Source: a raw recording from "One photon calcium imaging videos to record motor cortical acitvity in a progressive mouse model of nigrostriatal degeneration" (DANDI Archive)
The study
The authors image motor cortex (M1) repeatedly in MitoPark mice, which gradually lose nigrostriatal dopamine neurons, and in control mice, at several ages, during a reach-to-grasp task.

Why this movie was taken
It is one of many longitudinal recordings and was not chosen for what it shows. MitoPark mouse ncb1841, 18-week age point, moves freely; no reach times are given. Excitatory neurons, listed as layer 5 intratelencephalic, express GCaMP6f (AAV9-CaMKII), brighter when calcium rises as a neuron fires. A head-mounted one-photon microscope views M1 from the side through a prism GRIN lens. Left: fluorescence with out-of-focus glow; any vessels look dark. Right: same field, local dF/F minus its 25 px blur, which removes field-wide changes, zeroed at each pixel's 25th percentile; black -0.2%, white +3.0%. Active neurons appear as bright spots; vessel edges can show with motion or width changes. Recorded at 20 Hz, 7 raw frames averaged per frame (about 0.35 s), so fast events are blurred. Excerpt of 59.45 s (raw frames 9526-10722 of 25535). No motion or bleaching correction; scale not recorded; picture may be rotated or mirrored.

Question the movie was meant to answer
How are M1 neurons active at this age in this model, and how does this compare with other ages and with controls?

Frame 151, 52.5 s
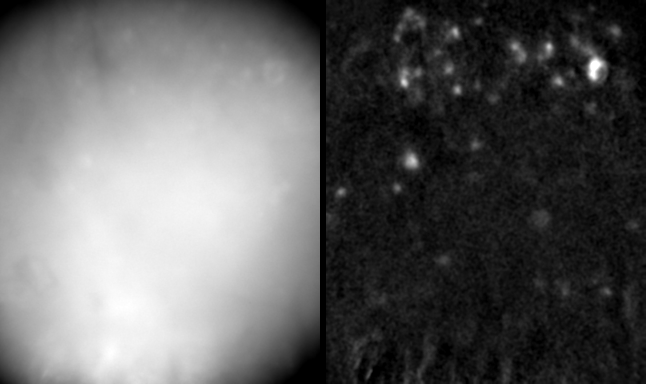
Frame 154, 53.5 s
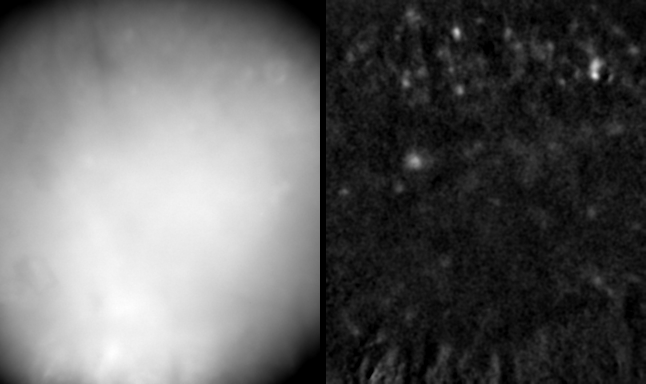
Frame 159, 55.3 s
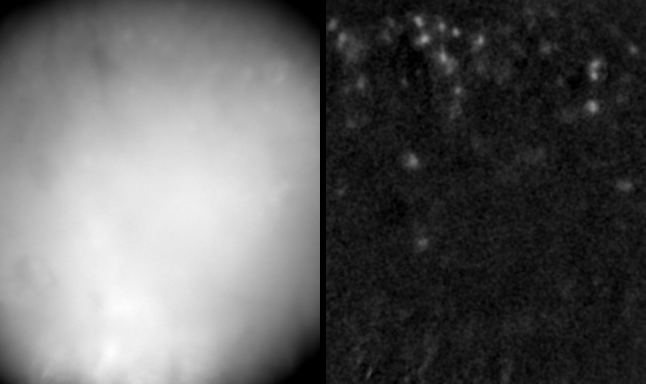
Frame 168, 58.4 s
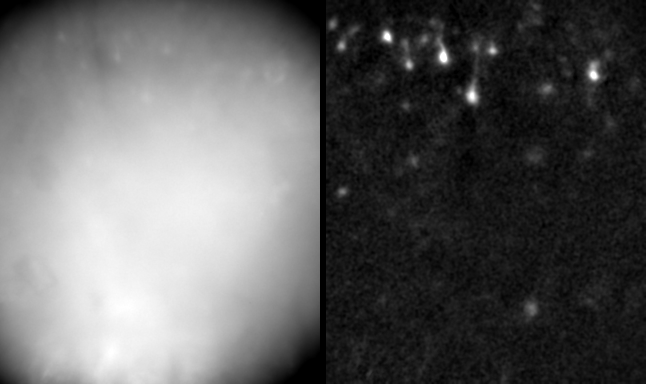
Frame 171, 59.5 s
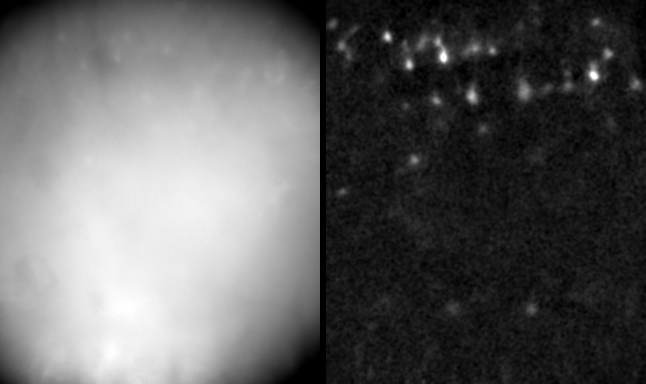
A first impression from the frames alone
Pyramidal somata with roughly parallel calcium-filled processes, one process fading before its soma. Frames: at 57.7-58.4 s bright somata carry thin processes pointing away from the quiet depth. By 59.5 s the lower soma's process is a stub while the soma remains bright. Established: apical dendrites run roughly in parallel, and thin branches can clear calcium faster than somata. Inference: these are probably apical dendrites invaded by backpropagating spikes, with dendritic spikes as an alternative. Seeing dendrite and soma together in one-photon images would allow compartments to be compared across disease stages.

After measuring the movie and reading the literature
Neurons light up together with a thin stalk
One clear motor-cortex neuron lights up together with a thin stalk, most likely its main dendrite; whether the stalk fades before the cell body rests on one final frame here, and faster fading in dendrites is already known.

The claim that a process fades before its soma is not established in this clip. It rests on the last frame of one event in one cell, at 2.5 to 3 times frame noise but only one standard deviation of slower fluctuation. Background glow and a neighbouring spot brighten over the same frames. The process cannot be followed further, and this soma has no second event to test.

The stalk itself is real. In the unclipped fluorescence it stands at 0.58% dF/F near the lower soma and about 0.3% further out, with frame noise of 0.05 to 0.07%; seven other directions around the same soma show much less. The tissue moved at most a quarter of a pixel, and the test recovered a known shift. It rises with the soma. Its proximal ratio to the soma is steady until the last frame, while the middle stretch drifts down from 0.25 to 0.13. The upper soma has a shorter process, but its late change is partly a separate spot switching on. Averaging could not draw such a line, though it hides the order of onset.

Across the clip, 9 of 55 other active cells show an upward process against 1 downward. The same detector also fires at quiet times, without that bias (6 up, 7 down). One of five other movies repeats it clearly: 23 of 109 cells up, 5 down, with long trunks visible by eye. The same mouse at 14 weeks is weak, a crowded movie is not safely above background, another has too few, and the one control shows nothing beyond its quiet-time rate. A dominant direction and attachment to the soma fit apical dendrites. That identity, and backpropagation as the cause, are inferred and untested: the brain-surface direction is not given.

Evidence on fading elsewhere is mixed. All 114 pooled events show none, and there the process tends to lead on the rise, against a simple soma-first picture. Among 31 isolated, unclipped cells the process is lower than the soma during decay in 21, and in 7 of the 9 strongest, but choosing processes bright at the peak biases this result. In one well-exposed cell the near trunk kept about 21% of peak against 39% at the soma rim, while its further stretch stayed higher.

Faster dendritic kinetics are already printed: a two-photon study of layer 5 reports tight soma-trunk coupling and slower rise and decay in the soma. I found no dendritic passage in the source preprint, whose figure could not be viewed. What remains is a real, ordinary view of a neuron and its probable dendrite; no disease effect was tested.

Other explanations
1. Blur or soma halo: ridge in one direction only; under 5%.
2. Vessel edge or motion: shift at most 0.24 px, process appears with the soma transient; under 3%.
3. Chance alignment of neighbouring cells: about 8% for B's continuous line; about 50% for A's late change; affects B's outer end. The detector also fires at quiet times, so counts include such cases.
4. Fading is noise or contrast lost in rising glow: local glow rose from 154 to 157 grey levels and (150,47) from 0.2 to 0.7-0.9 over frames 163-171; about 50%.
5. Dendritic spike: not excluded. Pooled process contrast leads the soma on the rise (0.56 v 0.19 four frames before peak), against a simple soma-first account, though neighbours and selection contaminate it.
6. Axon: not formally excluded; thickness and the shared direction favour a dendrite.

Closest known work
Nearest opened: PMC6974354 (passages), two-photon GCaMP6s of V1 layer 5 soma, trunk and tuft in awake mice. Same: tight soma-trunk calcium coupling, attenuation with distance, and 'rise and decay kinetics of calcium events were slower in the soma than in the dendrites'. It cites Beaulieu-Laroche 2019 and Kerlin 2019 (not opened). Differs: V1, head-fixed, two-photon, no parkinsonism. PMC10192216 (opened at one passage): V1 somata and apical dendrites in separate planes, nothing on one cell's decay. Not opened, abstract only: PMC13537764, PMC8211867. Searches for one-photon prism dendrites and for dendritic calcium in parkinsonian M1 found no close match. Left as new: only the setting (one-photon prism, freely moving MitoPark M1), no new biology.

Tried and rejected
Whole-clip soma-process correlation: no second event in soma B; correlation outside the event -0.03 proximal and 0.14 mid, uninformative. Looser event detector: many two-blob false positives. Event counts replaced by unique cells and a quiet-time null, which weakened the repeat from four movies to one clear. Pooled decay: no earlier fading; isolated subset: a tendency with selection bias. Random-place null inflated by real cells; rotated directions used instead. First registration failed, rerun. Last literature search refused, limit reached.
DATA HANDLING: averaging 7 frames cannot draw a line but hides onset order. The 25 px blur subtraction and rising glow can lower process contrast. The +3% clip hides soma A's rise to 4.4% and fall to 3.7%, but not soma B. The excerpt ends at the critical frame.

